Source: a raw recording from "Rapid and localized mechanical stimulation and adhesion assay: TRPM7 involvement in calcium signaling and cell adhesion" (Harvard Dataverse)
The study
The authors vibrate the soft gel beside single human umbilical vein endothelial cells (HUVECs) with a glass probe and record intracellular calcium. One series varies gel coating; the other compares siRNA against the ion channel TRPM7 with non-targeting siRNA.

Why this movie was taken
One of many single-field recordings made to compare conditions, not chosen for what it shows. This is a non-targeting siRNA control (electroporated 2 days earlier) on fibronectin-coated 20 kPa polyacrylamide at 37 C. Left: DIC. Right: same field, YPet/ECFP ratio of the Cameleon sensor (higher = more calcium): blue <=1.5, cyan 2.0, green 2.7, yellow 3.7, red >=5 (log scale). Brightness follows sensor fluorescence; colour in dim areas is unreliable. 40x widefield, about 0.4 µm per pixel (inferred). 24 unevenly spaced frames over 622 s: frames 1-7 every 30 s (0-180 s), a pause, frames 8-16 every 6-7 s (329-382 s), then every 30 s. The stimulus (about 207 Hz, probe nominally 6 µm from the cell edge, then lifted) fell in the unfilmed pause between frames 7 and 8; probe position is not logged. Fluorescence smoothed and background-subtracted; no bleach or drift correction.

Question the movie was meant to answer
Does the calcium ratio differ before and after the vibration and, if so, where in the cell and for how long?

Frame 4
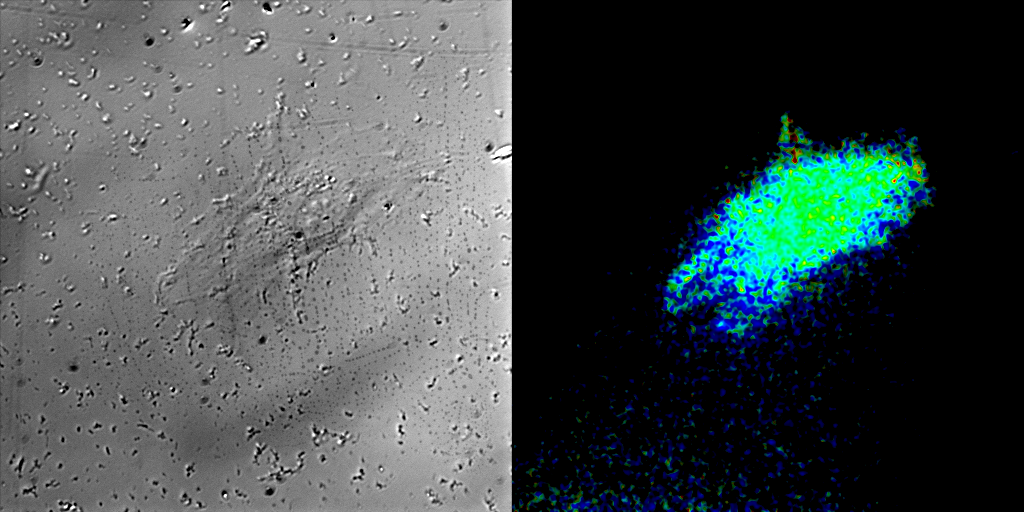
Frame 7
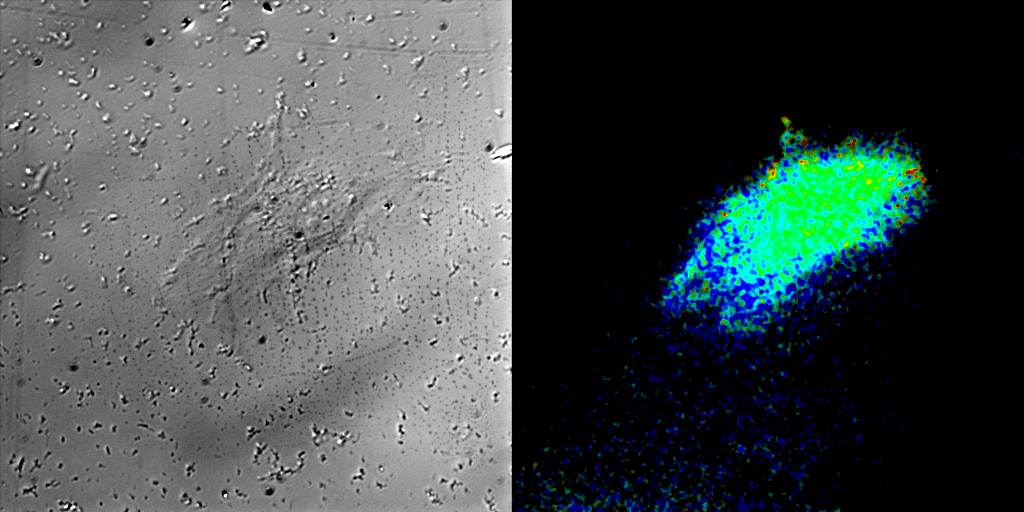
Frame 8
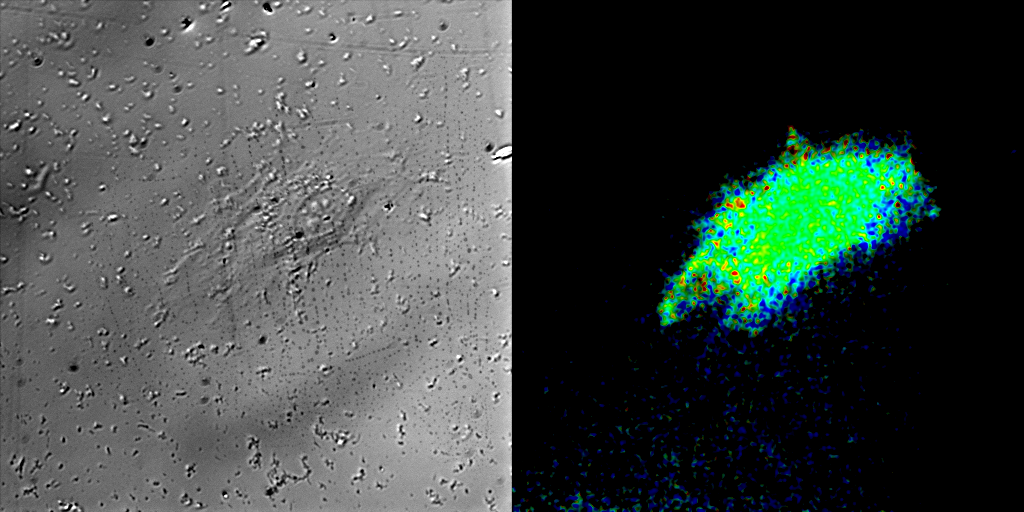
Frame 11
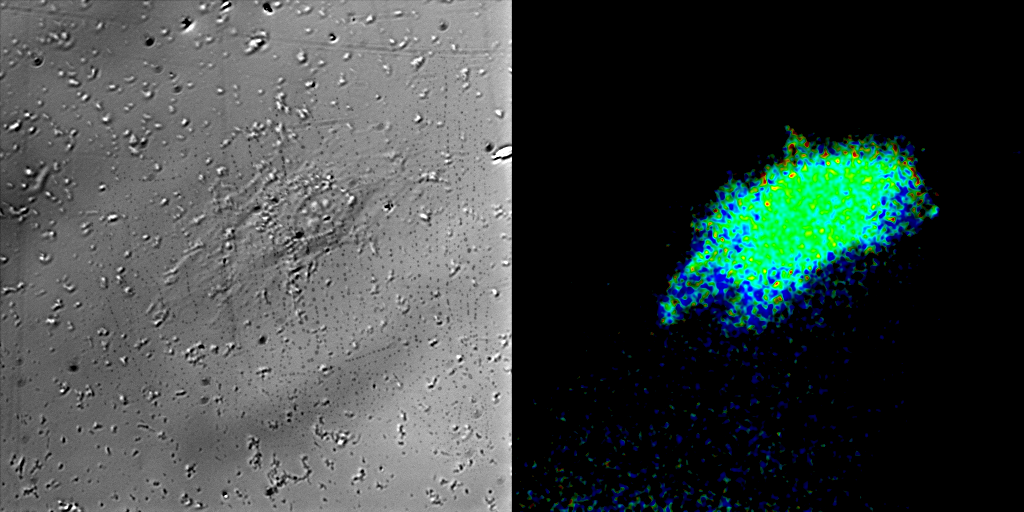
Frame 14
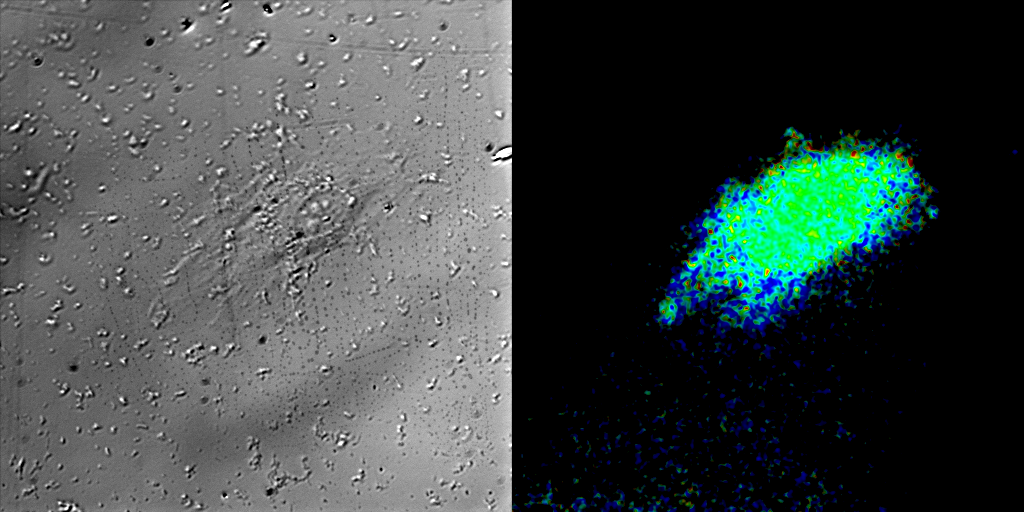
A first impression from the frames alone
Tapered end is already in fast calcium recovery when filming resumes, implying entry lasted until just before or was triggered by lifting the probe. Frames and earlier measurements: the ratio in the thinnest fifth is about 2.3 at frame 8 against 1.7 at rest. It loses half of the rise in one 6-7 s interval, with a time constant of about 6 s. Inference: extrapolating that decay back by only 20 s would multiply the excess more than twenty-fold, which is implausible for a ratio sensor. Free recovery therefore probably began only seconds to perhaps 10-15 s before frame 8. The filmed rise could be the end of sustained entry during vibration, or a separate response to probe removal as the indented gel recoils. Sensor saturation, or faster clearance at low calcium than at high, would loosen this limit.

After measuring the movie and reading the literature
Calcium already falling when filming resumes, as designed
In this one cell, calcium at the end inferred to be nearest the vibrated gel is high when filming resumes and loses half its rise in 7 seconds, as expected from a stimulus given seconds earlier; whether lifting the probe contributed is untested.

The test that would decide the lift idea, contact and lift without vibration, cannot be run: no such movie is listed and lift times are not logged. What follows concerns one cell, with five movies for comparison.

When filming resumes, its tapered end carries a real calcium rise. The ratio goes from 1.78 at rest to 2.34 at frame 8, then 2.04, 1.91 and 1.91. About half the rise goes in 7 s. The excess fades to nothing about 100 um along the cell. Colour clipping, brightness weighting and choice of pixels do not create it: extreme substitutions leave the fraction lost at 0.50-0.55. A background error of the right size would also have lifted the far end, which barely changed. DIC images are aligned between frames 8 and 9, though the tail changed shape during the pause.

The reader's constant of about 6 s is reproducible but describes only the first phase. It holds when the signal settles at 1.90 rather than at rest; a slow tail follows. The neighbouring fifth falls more slowly and the middle of the cell is unchanged at first. Some local loss may therefore be spreading rather than clearance; I did not separate them.

The fast decay does argue against 20 s or more of free recovery, which would need an implausible starting ratio. But the protocol already places the stimulus there: imaging restarted immediately after trigger and lift, a few seconds after the stimulus. Vibration is plotted to 180 ms and decays quickly, so there was no long vibration for entry to fill. Nor is the clock general. Of four responding cells among six examined, two lose over half the rise in the first interval. A third control cell does not fall measurably in its near-probe fifth, though a tighter region dips slightly. A TRPM7-siRNA cell is unchanged after one stimulus and loses 0.29 after the next. Continued entry or store release could explain such plateaus, so free decay cannot be assumed.

Lift remains confounded with the end of vibration. The authors' unshown data weigh against it indirectly: slow motion of this device gave no significant signal, and manual stretch with the earlier device gave none. Neither isolates lift. In osteoblasts, local rises last as long as probe contact, but that is direct touch in another cell.

I conclude that this is most likely the local transient the paper describes (Fig 3 caption and Results), caught partway through its fall. The measurement stands for this cell. The timing inference restates the protocol, and the lift idea is a sound experimental caution, not a finding. Continuous imaging through contact, vibration and lift would settle it.

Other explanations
1. Entry sustained during a long vibration until just before frame 8: contradicted by the paper's vibration of roughly 0.2 s; about 2%.
2. Separate response to lift and gel recoil, about 6%. For: lift immediately precedes filming; debris and tail texture changed across the pause. Against: 0.5-1 Hz motion of this equipment gave no significant calcium signal, and manual stretch of equal magnitude with the 2011 device gave no response. Both are 'data not shown' and neither is a lift control. No recoil is seen after frame 8, but recoil could have ended earlier. Needed test: contact and lift without vibration; cannot be run here.
3. Entry or store release continuing after vibration: a contributor rather than an exclusive rival. For: C9 and TRPM7 stimulus 1 do not fall over the first interval (within about 0.12), and this cell has a slow tail. It loosens the timing bound.
4. Background, focus, weighting or clipping artefact as the whole effect: below 2%.
5. Spontaneous transient during the pause: about 5%; none in 7 baseline frames of this cell, but 05-11 NONTARG C9 rises late over most of the cell, about a minute or more after its stimulus.

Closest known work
Nearest: PMC4422584 (source, opened). Same cells, stimulus, local transient and recovery, and the seconds-scale delay is stated. Left as new: only a decay estimate in one cell and a caution that vibration and lift are not separated; neither is a biological finding.
PMC3203865 (same group, 2011, opened): same HUVEC/Cameleon/gel approach, local and global responses inhibited by EGTA, gadolinium and streptomycin; manual stretch gave none. Differs: about 140 Hz, horizontal, probe 25 um deep; its methods passage does not mention lifting.
PMC4168753 (passages opened): osteoblast AFM indentation; local rises last in proportion to contact time, micro-injury responses continue after removal. Differs: cell type and direct contact.
PMC11166569 (passages opened): nanopipette indentation with localised influx; the passages found say nothing on removal.
PMC5960674 (abstract only): brief optical-tweezer pulses evoke transients in neuroblastoma cells.

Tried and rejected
- Single exponential to rest; clipping, weighting and chance pixels; uniform YPet background error; focus jump or gel recoil between frames 8 and 9.
- Decay rate as a general clock: first-step loss ranges from about -0.13 to 0.56 over five responses in four cells, and slow-cell taus are poorly constrained.
- Tighter top-10% regions gave tau 5.3 s (C10), 48 s (C9), 26 and 22 s (TRPM7, two stimuli). They were picked using post-stimulus frames, so the fixed-fifth values are preferred; these too were chosen on the mean rise of the first three frames.
- Literature on release or off-responses: no matching endothelial gel-lift result; a limited search.
- 05-11 TRPM7 C2 has steady whole-cell drift and is unusable for decay; two other listed movies were not opened.

